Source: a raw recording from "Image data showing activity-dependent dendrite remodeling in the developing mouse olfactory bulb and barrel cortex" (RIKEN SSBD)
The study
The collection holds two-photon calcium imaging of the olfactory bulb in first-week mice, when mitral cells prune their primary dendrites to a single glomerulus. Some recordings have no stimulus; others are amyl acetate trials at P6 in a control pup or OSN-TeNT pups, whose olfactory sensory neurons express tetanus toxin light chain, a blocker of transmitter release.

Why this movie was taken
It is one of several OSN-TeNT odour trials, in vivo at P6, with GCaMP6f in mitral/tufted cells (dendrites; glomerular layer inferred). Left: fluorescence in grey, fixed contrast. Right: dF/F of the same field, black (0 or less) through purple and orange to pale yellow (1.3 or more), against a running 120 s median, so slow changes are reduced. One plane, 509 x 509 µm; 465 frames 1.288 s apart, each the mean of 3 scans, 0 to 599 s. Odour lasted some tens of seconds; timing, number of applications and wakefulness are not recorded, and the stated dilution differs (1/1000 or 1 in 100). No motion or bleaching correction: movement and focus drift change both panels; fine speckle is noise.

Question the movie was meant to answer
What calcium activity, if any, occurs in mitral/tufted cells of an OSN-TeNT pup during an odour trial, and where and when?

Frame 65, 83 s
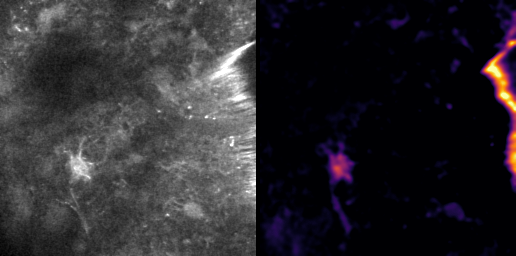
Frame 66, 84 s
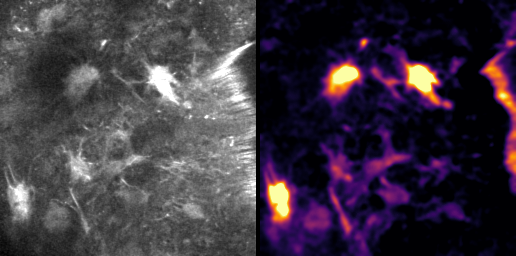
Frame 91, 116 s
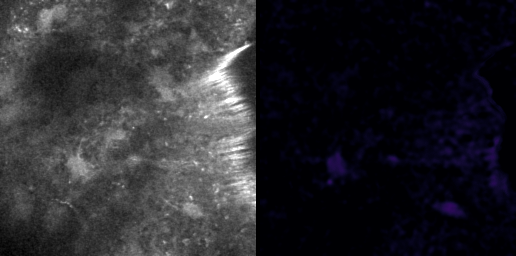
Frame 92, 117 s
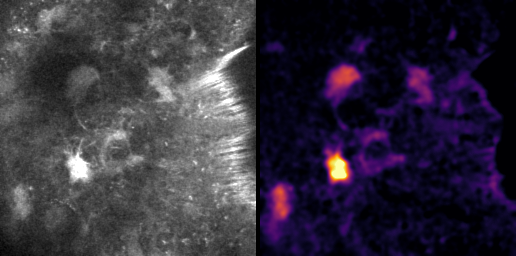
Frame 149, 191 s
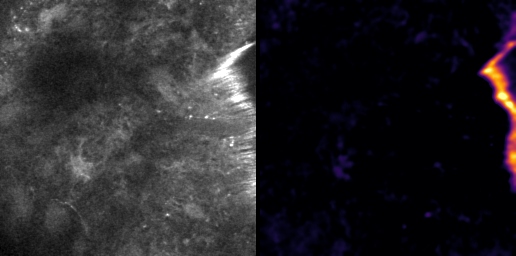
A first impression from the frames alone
A small set of dendrites flashes every 120 s although sensory release should be blocked. Seen: the same processes flash at about 31, 151, 271, 391 and 511 s, fade within about 5 s, and were noted at no other time; the burst tufts stay nearly silent. Established: TeNT cleaves VAMP2 and should block transmitter release from sensory neurons. Inference: an external clock, probably odour delivery, reaches these cells. Possible routes are sensory axons that escape TeNT, airflow or touch acting through another pathway, or arousal input. The response is brief although odour is said to last tens of seconds, so it may mark stimulus onset or offset.

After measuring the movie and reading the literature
Few dendrites flash with a two-minute rig clock
In one newborn mouse whose smell-sensing neurons should be unable to signal, the same few brain-cell processes lit up for two or three seconds at all five two-minute marks, each just after a brief dark band in the image that points to the imaging rig as the clock; whether odour, a click or an air puff excites the cells was not tested.

In this OSN-TeNT pup a few dendrites flash every 120 s, as the first reader said. What excites them is untested: there is no valve record, blank-air trial or toxin staining, and the flash did not repeat in any of the three other movies opened.

Two patches at the top edge, a thin curved process and a long lower-right process all peak at 5 of 5 times, in frames 25, 118, 211, 304 and 397. Corrected for a field-wide brightening, all 20 structure-events remain 1.38-2.95 fold above baseline. Because these structures were picked from the events, I defined regions on four events and tested the fifth: 58 of 85 exceeded every non-event frame and 27 did not. Between events the patches and lower-right process stay below 0.3 dF/F; the curved process also joins bursts weakly. The burst tufts mostly ignore the clock, with exceptions at events 1 and 4.

The new evidence concerns the clock. In the frame before each flash, a band of rows falls to about two thirds of normal, as if one of three averaged scans were dark. Four of the five are among the five strongest bands of 465 frames; the fifth is cut by the frame edge and ranks 33. In Pup1_Image0003 the three strongest bands before 560 s fall in predicted frames, though the first two marks show none; Pup2 shows no clear band. The clock therefore most likely belongs to the rig. Valve switching is the natural candidate, but a laser or microscope routine could leave such a mark.

That mark also raises an artefact rival. Field brightness rises 7-25% after the band, and static detail correlates slightly less at several events, below the usual range in 1 of 15 tests. Yet the local rise is far larger than the field's, and in-plane movement does not brighten these structures. A small axial jump is unlikely but not excluded. I put a real calcium response at 0.90.

The route is open. Odour through sensory axons with too little toxin fits the small, repeated set; a click, puff or arousal fits the brevity. Residual odour activity is a known kind of result: amyl acetate still induces c-fos in Cnga2-null mice (PMC3538715). Imai's review (PMC11873734) accounts for the bursts, not the flashes. The probable source paper could not be read and may report the protocol. What remains new is a rig-locked response at 5 of 5 marks in one pup, and dark bands that may help recover missing event times in some recordings.

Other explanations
1. Click, puff, touch or arousal by a route not needing odour-evoked sensory release: 0.27. For: brief, with no second locked response later in the cycle. One process is already 1.83 fold up in the band frame itself at event 2, which hints at a sub-second latency, but at events 3-5 it is only 0.98-1.14 there. Against: restricted to the same few processes. Not separable here.
2. TeNT-resistant or non-vesicular signalling from sensory neurons with the toxin fully effective: 0.06. No direct evidence for or against.
3. Optical or instrument artefact (laser dropout and overshoot, or focal jump): 0.09. For: the dark band, the 7-25% field brightening, a lateral image step at events in the first registration, somewhat lower static-structure correlation, and a 3-14% field dimming in Pup1_Image0003. Against: field-corrected 1.38-2.95 fold local rise, different participants per event, and no flash in Pup1_Image0003 despite its bands.
4. Intrinsic 120 s oscillator: 0.01. The hardware mark speaks against it.
5. Other, including a mosaic or mislabelled pup with largely normal transmission: 0.12, untestable.

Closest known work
PMC3538715 (passages opened), nearest: amyl acetate still induces c-fos in a large number of glomeruli in Cnga2-null mice. Same: leftover activity to the same odour with the main pathway disabled. Differs: transduction mutant rather than release block; c-fos without time resolution; not P6 imaging. TeNT acts downstream, so that route does not itself explain the flashes.
PMC11873734 (Imai 2025 review, passages opened): bulb-generated, glomerulus-specific activity from P3, unaffected by naris occlusion, which accounts for the bursts. No odour-locked response in OSN-TeNT pups in the passages read.
PMC7331729 (abstract only): TeNT light chain cleaves VAMP1, 2 and 3 and abolished vesicle fusion in cultured hippocampal neurons.
PMC10644373 (passages opened): same group, morphology. PMC5943276 (opened, no match) and PMC6325062 (opened, nothing relevant). PMC4585128 (abstract only): habituation after 30 s odour.
LEFT AS NEW: a rig-locked calcium response at 5 of 5 marks in one OSN-TeNT pup, and the dark bands as a time mark; both unverified against the unread source.

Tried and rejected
COULD THE PROCESSING MAKE IT? The running median: no, flashes are in the raw panel and in unbaselined values. Averaging of three scans: it dilutes the dark scan to about two thirds and blurs onset, but cannot create a selective rise. Spliced or repeated frames: smallest consecutive difference 5.1 grey levels. ROI selection bias: tested by leaving one event out, 58 of 85 pass. Excerpting: all 465 frames used. The 8-bit, gamma-coded export makes late, dim dF/F values less exact.
MOTION: first registration showed 0.5-1.2 px steps at events; a static lower-right area gave up to 0.8 px, after event 4, with correlation falling to 0.77. The first focus test used an area partly overlapping an active process; repeated with active pixels removed. Axial shift has no direct test.
Do events suppress bursts? No burst peak within 12.9 s after an event, p = 0.063: not supported.
A pre-flash dip that looked biological is the dark band.
Pup2: no reliable locked step or band.

